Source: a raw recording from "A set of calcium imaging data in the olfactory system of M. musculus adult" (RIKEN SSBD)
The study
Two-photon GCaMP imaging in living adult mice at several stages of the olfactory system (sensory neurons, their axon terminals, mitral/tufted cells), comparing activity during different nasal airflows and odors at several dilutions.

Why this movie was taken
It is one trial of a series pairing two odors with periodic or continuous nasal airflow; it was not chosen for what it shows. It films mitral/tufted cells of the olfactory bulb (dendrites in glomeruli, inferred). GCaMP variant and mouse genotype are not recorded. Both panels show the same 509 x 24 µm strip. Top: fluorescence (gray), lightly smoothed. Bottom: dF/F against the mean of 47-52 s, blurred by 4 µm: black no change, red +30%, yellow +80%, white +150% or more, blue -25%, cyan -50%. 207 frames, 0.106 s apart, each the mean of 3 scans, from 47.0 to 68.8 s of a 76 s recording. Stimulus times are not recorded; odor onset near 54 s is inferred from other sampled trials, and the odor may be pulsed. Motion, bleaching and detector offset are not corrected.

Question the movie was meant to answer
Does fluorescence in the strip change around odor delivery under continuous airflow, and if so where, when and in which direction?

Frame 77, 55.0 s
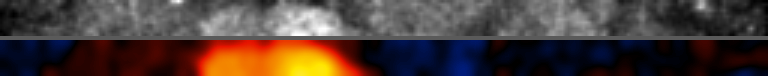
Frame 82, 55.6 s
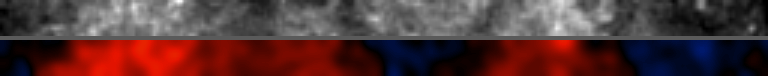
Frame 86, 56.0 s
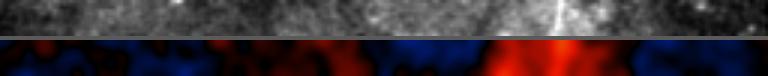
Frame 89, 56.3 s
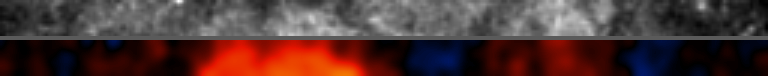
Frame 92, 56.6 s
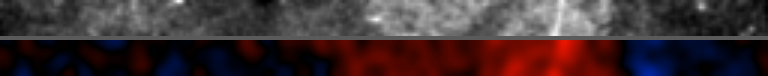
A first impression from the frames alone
Mitral/tufted dendrites burst every 0.6 s under nominally continuous airflow, only during the odor period. Seen: ten zone-wide bursts from 55.0 to about 60.5 s, with onsets 0.60-0.61 s apart. There is no such rhythm before, and the eleventh burst, due near 61.1 s, is absent. Established: steady nasal flow should weaken sniff-locked input, and free breathing is rarely this regular. Inference: the odor was probably delivered in pulses at the series' artificial-sniff period, so 'continuous airflow' may not mean continuous odor. An odor-gated bulb oscillation is less likely, but would be the more novel reading. The answer decides whether this trial can count as a non-rhythmic control.

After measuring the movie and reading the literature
Smell pulses probably drive rhythm despite steady airflow
During the odor period, one patch of a mouse's smell-processing brain area flashed ten times at about 0.6-second intervals; three of three steady-airflow recordings from the same field did likewise, which suggests, without proving it, that the odor was puffed on a timer rather than the brain making its own rhythm.

First, what is missing: no valve, airflow or breathing trace, no odorless blank, no truly constant odor, no receptor-axon movie, no unaveraged scans. The cause below is inferred, and every movie appears to show one field of one animal.

What is seen: one glomerular zone of mitral/tufted neuropil, 135-235 µm along the strip, fires ten bursts from 55.0 to 60.5 s, then none. Intervals after the first average 0.605 s (SD 0.017); bursts 3-10 fit 0.602 s with 10 ms residuals. Peaks are 0.9-2.1 dF/F over a baseline SD of 0.042; the 1.66 Hz fit reaches R2 0.88 against at most 0.08 before and after. In-plane motion, saturation and repeated frames do not explain it; averaging three scans would cut an aliased faster rhythm to 20% or less. The other three zones do not burst this way, and resting-image match dips slightly during odor.

Why: three of three continuous-flow trials show ten onsets. In the two benzaldehyde ones, all eight zone-trials give ten onsets at 0.599-0.605 s. The benzaldehyde periodic trial has the same period during odor. Both periodic trials also have the rhythm before odor in zones 0, 1 and 3 (R2 0.94-0.97); the same full-window fit finds at most 0.09 in the twelve continuous zone-trials. So the airflow looks steady and the odor looks pulsed on the rig's clock, about 90% likely. Breathing, a bulb-made oscillation or flow changes from valve switching remain open at low odds. Zone 0, which follows periodic flow, hardly follows here (raw amplitude 0.004 versus 0.051), but odor suppression could mask a flow response.

Against: the first interval is longer in the benzaldehyde continuous trials (0.78 s); one of them (Bz_96) reaches R2 0.19 in short pre-odor windows and 0.55 after odor in zone 3, at small amplitude.

For the reader's question: if this is right, the trial controls for rhythmic airflow, not for rhythmic odor; its pre-odor segment is the non-rhythmic part.

Two details: zone 3 carries a weak rhythm about half a cycle from zone 1, and zone 1's apparent change of sign between flow conditions is largely a dF/F baseline effect.

The record has no paper text; Iwata et al. 2017 is a likely source that I could not read. Output neurons following odor pulses at constant delivered flow is known (PMC9145232), and continuous odorless flow was reported not to induce the rhythm (PMC3027679). The rhythm is real and probably ordinary.

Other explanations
(a) Airflow itself becomes rhythmic during odor, for example through valve switching, adding mechanosensory input: 10% as a contributor, about 3% as sole cause. Against: zone 0 follows periodic flow (raw amplitude 0.051 during odor in Val_102) but shows 0.004 here; zone 3, 0.149 there and 0.025 here. Odor-driven suppression of these zones could hide a flow response, so this is not a clean exclusion. An odorless blank is missing.
(b) Free breathing or residual respiration: about 3%. Against: no matching rhythm in full pre-odor windows and the same period as the pump-driven trials. Odor could unmask a subthreshold breathing rhythm; no respiration trace. The small post-odor rhythm in Bz_96 zone 3 is a point in favour.
(c) Odor-gated oscillation made in the bulb: about 2%. Against: same period for both odors and as the rig clock, ten cycles in 3 of 3, abrupt stop, intervals that do not drift. Not formally excluded.
(d) Motion, aliasing or coding artefact: about 1%. Zone-limited, negligible in-plane shift; axial motion only judged indirectly, with the slight template changes noted.
(e) Mislabelled periodic-flow trial: under 1%. No pre-odor rhythm.

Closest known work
Nearest: PMC9145232 (passages opened): mouse mitral/tufted cells follow 2-20 Hz odor pulses, with blank valves holding airflow constant and residual-flow blank trials; coupling exceeds that to constant odor. Same: output neurons follow odor pulses at constant delivered flow. Differs: electrophysiology, 2 Hz and faster, freely breathing animals rather than imposed steady nasal flow, different odors. Left as new here: at most the example itself (calcium imaging, 1.67 Hz, imposed steady flow), no new principle.
PMC3027679 (passages opened): in tracheotomised rats continuous odorless nasal airflow never induced the slow rhythm; modulated flow did. Same: no rhythm under steady flow before odor. Differs: rat, LFP; pulsed odor on steady flow not found in the passages read.
PMC7378796 (passages opened): respiration-locked GCaMP signals in receptor and projection neurons. Differs: no pulsed odor on steady flow in the passages read.
PMC13330860 (passages opened): theta organizing odor processing in the human bulb without rapid sniffing; nearest support for a bulb-made rhythm, but 2-8 Hz, human, LFP.
PMC4585128 (passages opened): mitral/tufted GCaMP2 habituation with a 30 s continuous odor pulse. No rhythm in the passages read.
PMC8127944 (abstract only): mitral/tufted activity under fluctuating plumes.

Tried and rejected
In-plane motion, saturation, duplicated frames, aliasing through the three-scan average as sources. A strip-wide oscillation: rejected, zone 0 has no 1.66 Hz component above its null. Onset detection in zones 0, 2 and 3 of the main movie gave irregular intervals (fitted 0.46-0.65 s); it was not used, and sine fits with window nulls replaced it. The same detector also missed or added onsets in periodic trials (9-12 found; a 1.26 s gap in Val_102 zone 1), so those counts are not used as evidence. Apparent opposite sign of zone 1's valeraldehyde response: largely a dF/F baseline effect. Zone 0's 3.3 Hz component: above its null, one trial, not pursued. Cross-correlation shifts not used, because burst shapes differ between odors; the correlations themselves were 0.94-0.98.

